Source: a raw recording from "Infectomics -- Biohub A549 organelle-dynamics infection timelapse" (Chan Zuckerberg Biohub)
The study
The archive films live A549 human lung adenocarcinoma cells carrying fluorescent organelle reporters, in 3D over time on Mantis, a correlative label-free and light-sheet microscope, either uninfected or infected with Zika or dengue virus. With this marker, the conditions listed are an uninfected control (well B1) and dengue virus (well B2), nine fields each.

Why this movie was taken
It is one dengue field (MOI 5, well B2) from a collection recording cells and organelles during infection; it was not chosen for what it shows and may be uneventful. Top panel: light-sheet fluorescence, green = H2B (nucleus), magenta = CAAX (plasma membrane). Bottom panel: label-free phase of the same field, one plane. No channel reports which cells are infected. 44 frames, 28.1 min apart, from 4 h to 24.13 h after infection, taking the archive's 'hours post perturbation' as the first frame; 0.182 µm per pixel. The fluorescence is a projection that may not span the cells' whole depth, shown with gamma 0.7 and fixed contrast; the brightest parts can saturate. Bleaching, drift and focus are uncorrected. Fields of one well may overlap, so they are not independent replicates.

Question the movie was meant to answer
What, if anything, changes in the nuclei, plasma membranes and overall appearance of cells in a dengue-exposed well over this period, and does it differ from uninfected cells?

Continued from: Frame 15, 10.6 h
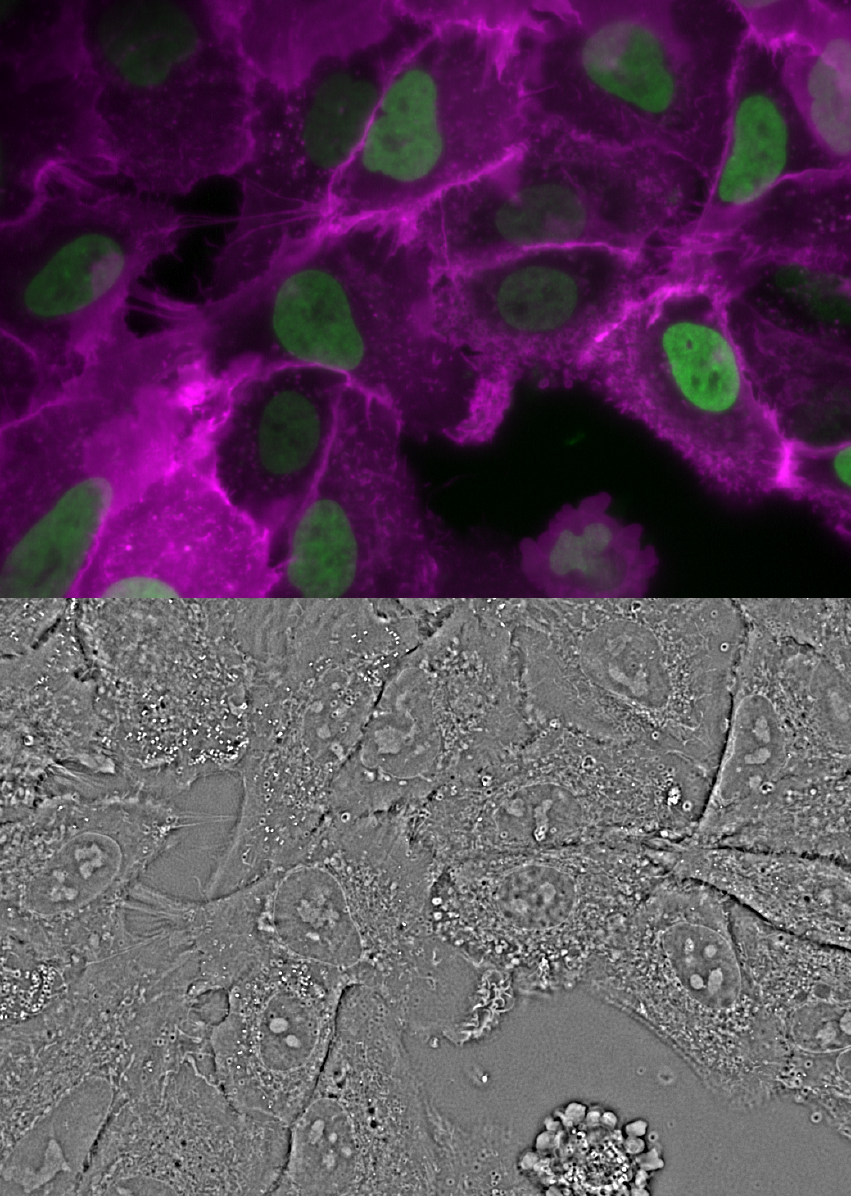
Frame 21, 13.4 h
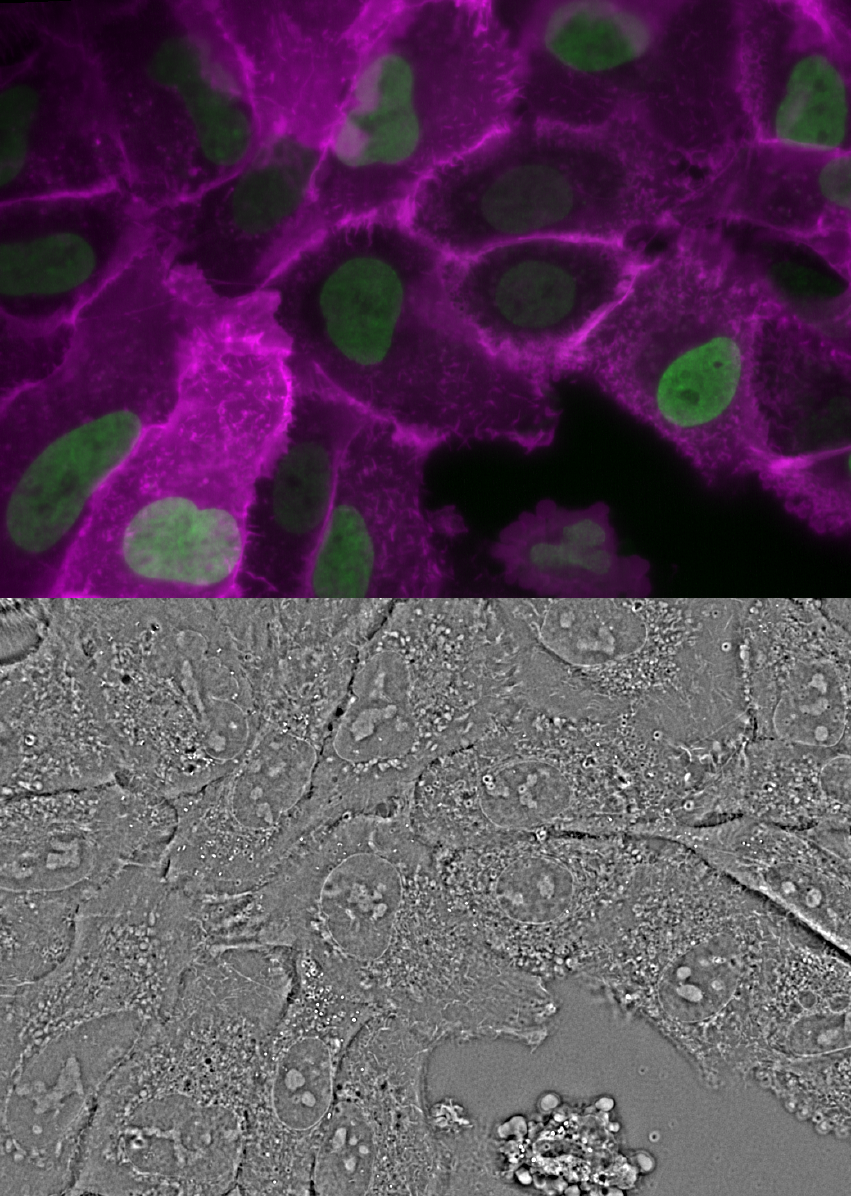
A cell at upper left has divided, and the sheet has sealed its upper opening after it. By 11.0 h this bordering cell had rounded up, leaving a fan of retraction fibres and a wider hole, and its H2B was no longer a smooth nucleus but a small, jagged clump of condensed chromosomes: mitosis. By 11.5 h the cell was respreading, beaded along its edge, around a bar-shaped re-forming nucleus of about 105 µm². By 12.0 h that nucleus had enlarged to about 195 µm² and curved around a cluster of CAAX puncta, probably endosomes or Golgi near the centrosome. Such rapid swelling fits decondensation in early G1; the sister is probably out of view. The opening had closed by 12.9 h, so mitotic exit helped fill it.

The CAAX-rich cell below pushed a ruffled front upward, now a broad, finely serrated lamella, and its notched nucleus followed into view. The cell beside it lost its thick ruffle by 11.0 h, ruffled again at 12.4 h, then spread into the lower gap, so ruffling here probably alternates with productive spreading.

A beaded CAAX-positive strand beside the isolated cell at 11.5 h was gone by 12.0 h, and that cell keeps blebbing around unfragmented H2B. The other visible nuclei remain interphase, with no recognisable dengue effect.

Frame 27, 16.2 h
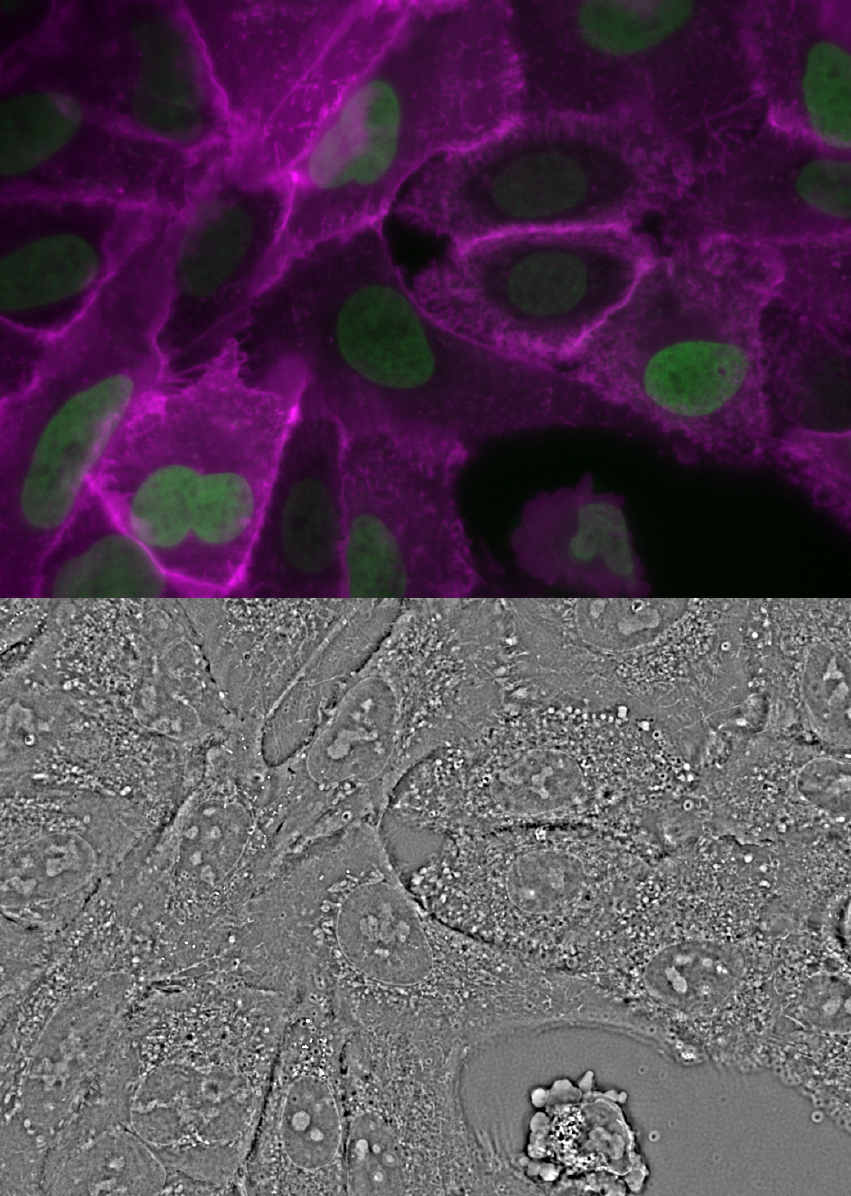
The sheet is again trading protrusion for retraction. The CAAX-rich cell at lower left has reversed: its serrated lamella frays into spikes by 14.3 h and pulls back roughly 10 µm, leaving fibres that are probably still anchored at old adhesions. As its body squares off, its nuclear notch deepens into a two-lobed outline by 15.2 h. It could be one constricted nucleus or two overlapping ones, and no mitotic chromosomes were seen.

The central cell shifts its nucleus about 7 µm toward the lower gap, and its lamella fills that gap's ragged upper corner. Behind it, a new pore opens by 14.3 h and grows as the two cells to the right draw back with beaded, ruffled edges. The central cell's smooth, concave edge there suggests tension, perhaps from an actin cable.

At far right, the narrow cell withdraws its long process by 15.7 h and leaves view. The isolated cell has fewer, coarser blebs, but phase now resolves a smooth nuclear envelope enclosing nucleoli, and its H2B is a broad, lobed sheet. That is an intact interphase-like nucleus, so this is more likely a living, poorly attached cell with a weak or over-contractile cortex than an apoptotic one. Other visible nuclei remain interphase, with no recognisable dengue effect.

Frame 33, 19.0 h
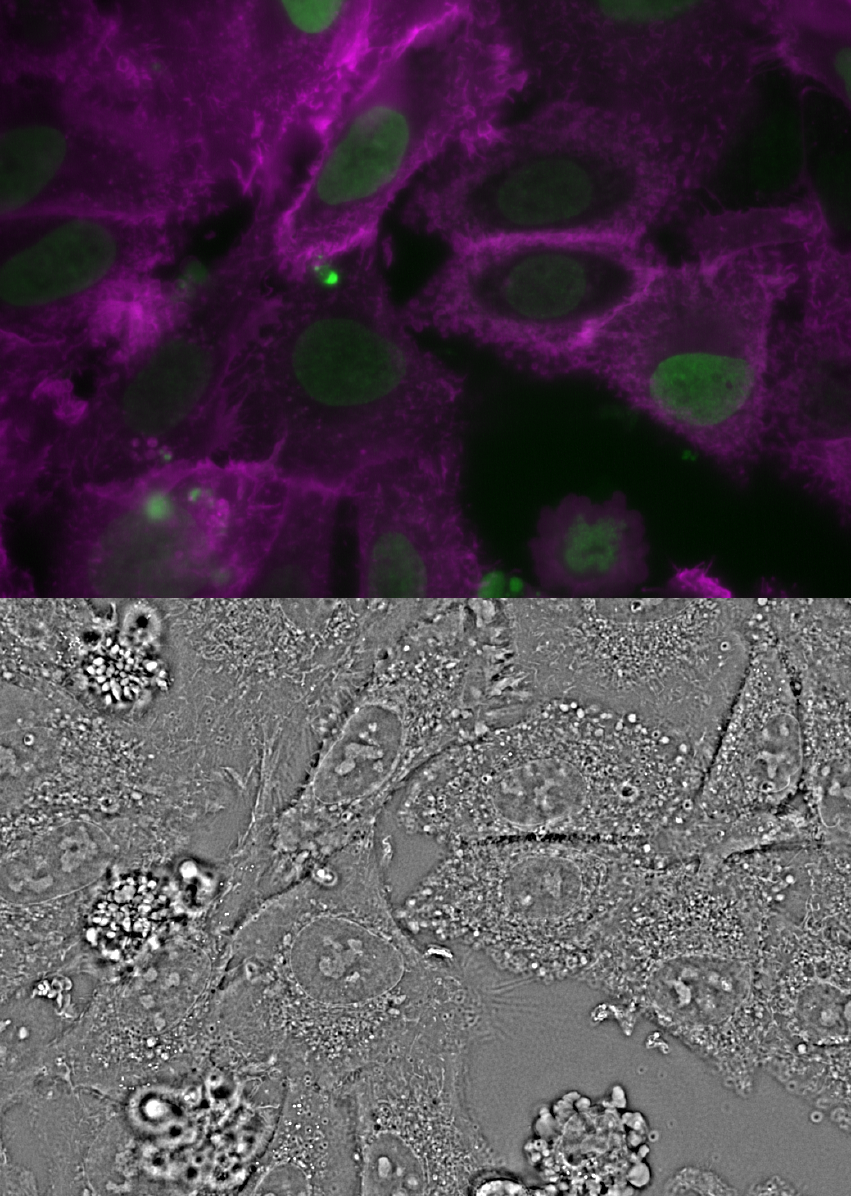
The sheet has started losing cells, and apoptosis is the likely mechanism. The CAAX-rich, two-lobed cell is intact at 16.6 h, but by 17.1 h it has collapsed into clustered blebs containing separate H2B-positive balls. Chromatin fragmentation and blebbing this abrupt suggest caspase activation. Its earlier fraying and retraction, which I read as motility, may have been an early sign.

Its long-nucleus neighbour follows. By 18.0 h it has torn back, leaving long retraction fibres around a crumpled nucleus shrunk from about 265 to 160 µm², and by 18.5 h a blebbing body lies there. The body present farther along at 19.0 h may be the same one, loosened.

A third cell dies at upper left. The daughter of the 11.0 h division still has a crescent nucleus with a nucleolus at 18.0 h; by 18.5 h that nucleus is gone, a gap has opened, and a blebbing body sits in its place, so it survived mitosis by about 7 h. Scattered H2B-positive fragments are probably debris from these deaths.

Survivors lose anchorage and rearrange: the central cell's strip along the lower gap gives way by 18.5 h, while a CAAX-positive edge spreads around the first corpse.

Dengue cytopathology is now plausible, but neighbour-induced death or light damage is too; uninfected fields must decide.

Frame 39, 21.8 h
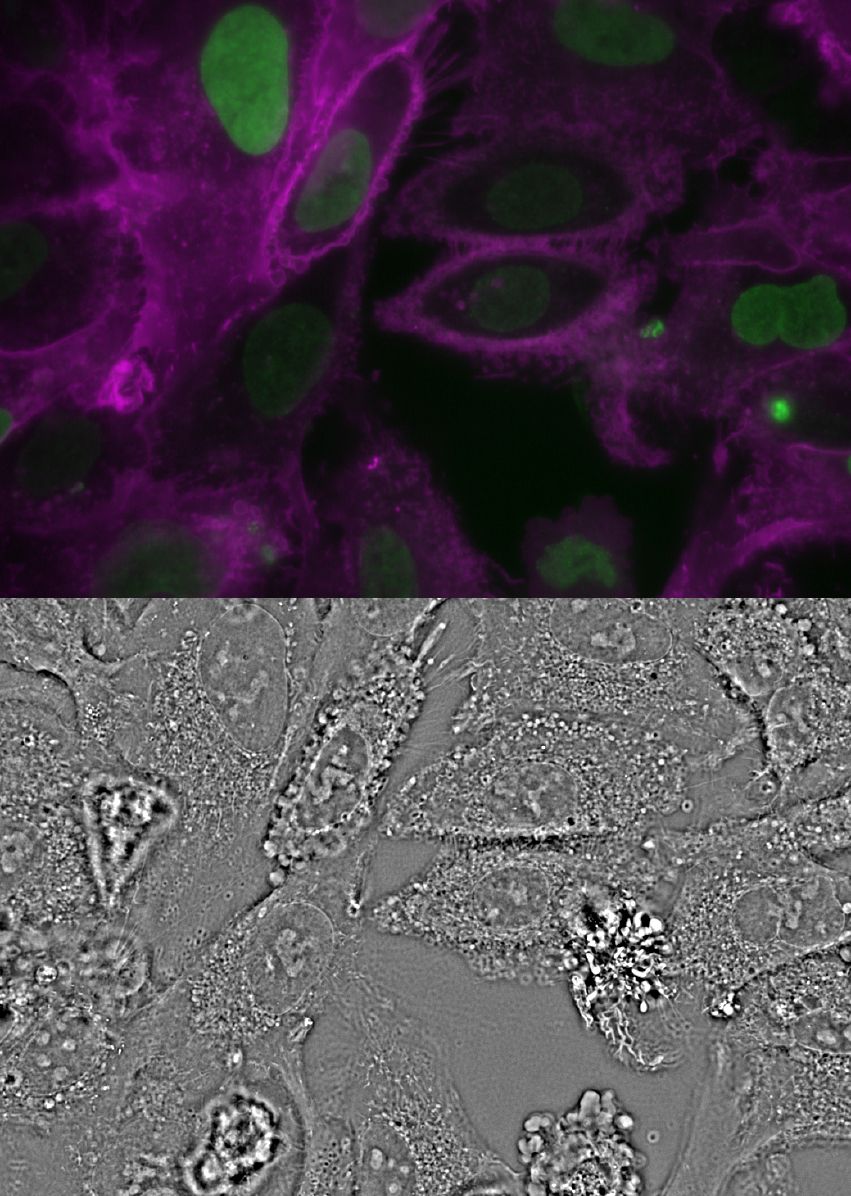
The sheet is losing another cell while its survivors fill the space left by the dead. The right-hand cell is still spread, with a smooth nucleus, at 19.9 h. By 20.4 h it is a cluster of blebs with small H2B-positive fragments, so apoptosis is likely, here with little prior fraying. The corpse then shrinks and sheds a piece, while a cell with a two-lobed interphase nucleus moves in from the right.

At upper left, a CAAX-rich lamella sweeps over vacated ground between 19.4 and 19.9 h, ruffles at its tip, and a bright nucleus follows into view. The compact body there slides about 25 µm the same way, probably carried on the living cell. The first corpse has compacted and its H2B balls have faded, consistent with degradation, perhaps after engulfment.

By 21.8 h the elongated cell has retracted, leaving fibres and a beaded margin around an intact nucleus: reversible retraction or early death. Repeated deaths fit dengue cytopathology but do not establish it.

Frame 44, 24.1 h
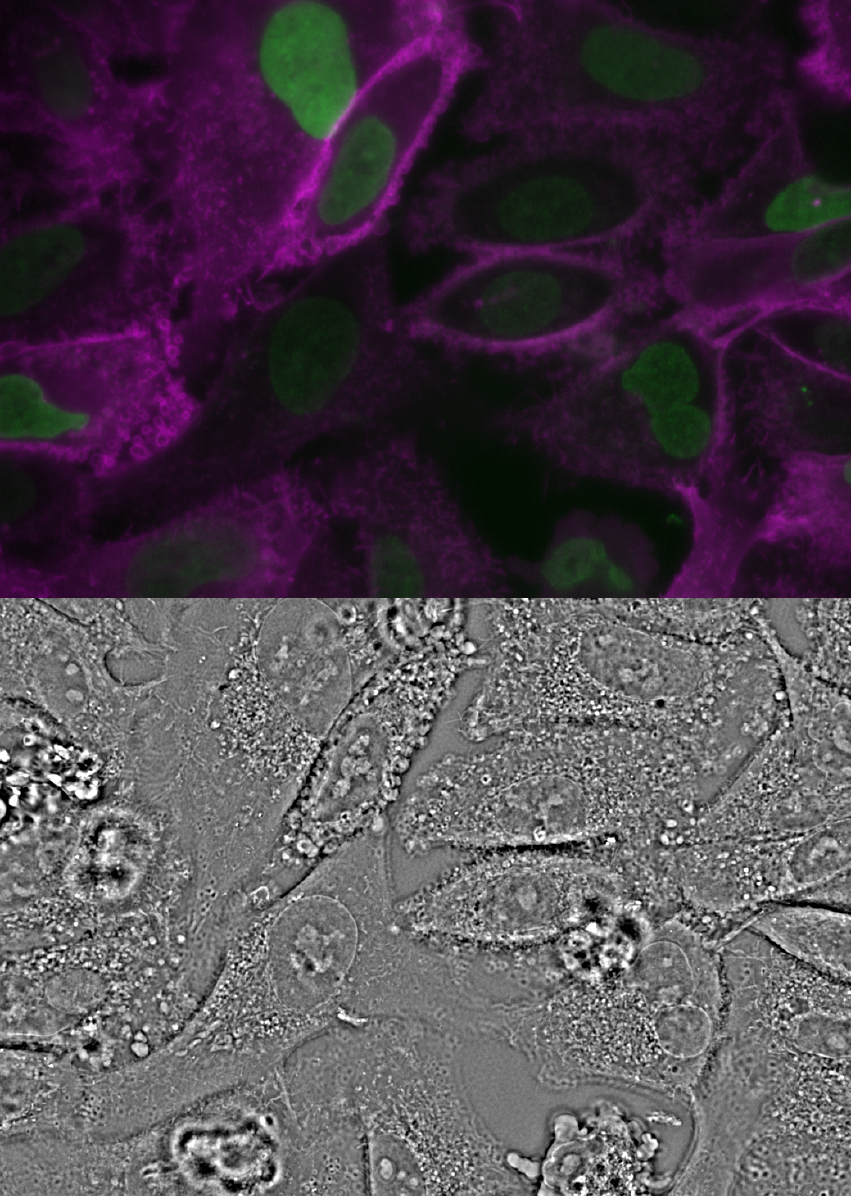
The survivors are still crawling into vacated ground while corpses are broken down. The cell with the two-lobed nucleus moves about 20 µm past the third corpse into the lower gap, turning its nucleus from crosswise to upright. Phase now outlines two nearly separate rounded compartments, so it may be binucleate. The corpse loses its fibrous tail and compacts, and its H2B fragments fade, consistent with degradation.

At lower left, a CAAX-rich cell pushes in with a nucleus drawn to a point. From 23.2 h, ring-like membrane blisters crowd its front. Its chromatin is intact, so bleb-driven protrusion is plausible, but early apoptosis is not excluded. The large CAAX-rich cell above withdraws by 24.1 h, leaving strands across a fresh pore.

The elongated cell keeps its beaded margin and smooth nucleus, which weakens early death. New blebbing debris at its upper end, with H2B specks at 22.7 h, has an unseen origin, as does another blebbing body that comes in at the left edge by 24.1 h. The isolated cell still blebs around a lobed, unfragmented nucleus.

Overall, this field shows late cell loss amid continuing motility. Dengue is a plausible cause, but nothing in this field reports infection, so it remains unproven.

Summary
A549 cells form a loose sheet that moves by actin-driven spreading and ruffling, balanced by adhesion release and retraction. From 4 to about 16 h, the cells mostly rearranged. The narrow cell that first bridged the upper gap slid into the sheet by 5.4 h. The cleft-nucleus cell took over the bridge, advanced, then reversed and released its tail by 10.6 h, and neighbours sealed that opening by 12.9 h. Division continued: a cell at upper left rounded up with condensed chromosomes at 11.0 h and had a re-forming nucleus by 11.5 h, and a lower-margin cell probably divided at about 4.5 h. One isolated cell blebbed from the first frame to the last around a lobed nucleus that never fragmented, so it was probably alive and poorly attached.

Cell loss then began within the sheet. The CAAX-rich, two-lobed cell collapsed between 16.6 and 17.1 h into blebs containing separate H2B-positive balls, probably by apoptosis. Its neighbour tore back at 18.0 h, leaving a blebbing body by 18.5 h. The visible daughter of the 11.0 h division also became a blebbing body between 18.0 and 18.5 h. A right-hand cell fragmented between 19.9 and 20.4 h. Survivors crawled into the vacated ground through 24.1 h while corpses compacted and their H2B faded.

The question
The movie answers partly. Nuclei and membranes were reshaped reversibly throughout; then four sheet cells died between 16.6 and 20.4 h. At 24.1 h most survivors remain spread with intact nuclei, though some margins are beaded, and no sustained nuclear change was shared among them.

Compared with three uninfected fields, motility, division, beaded margins and persistent blebbing around an intact nucleus are not distinctive, because all occur there. H2B and CAAX also dim there, which points to bleaching. Death differs: two other dengue fields each lose a previously intact sheet cell (by 16.2 h and by 20.4 h), while no such collapse was recognised in the three uninfected fields. This fits dengue cytopathology, but each condition is one well, fields may overlap, deaths are few, and no marker identifies infected cells.

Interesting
First, the cell that divided at 11.0 h died about 7 h later, and in another dengue field a daughter of a division near 15 h died by 20.4 h. Infected cells might tolerate division poorly, but two cases could be chance. Confidence is low. Track daughters across all 18 fields and stain them for viral antigen.

Second, division is not abolished in the dengue well: at least six clear divisions occur in three dengue fields and at least nine in three uninfected ones. Confidence that division continues is high; confidence in any slowing is low, because cell numbers were not matched. Count divisions per cell with a cell-cycle reporter, and vary the light dose.

Third, blebbing and death can be separated. The isolated cell blebs for 20 h without fragmenting, and an uninfected blebbing cell flattens again within hours, whereas dying cells collapse and fragment between two frames. This suggests a weak or over-contractile cortex rather than committed death. Confidence is moderate. Combine actin and caspase reporters with viral-antigen staining of the same cells.

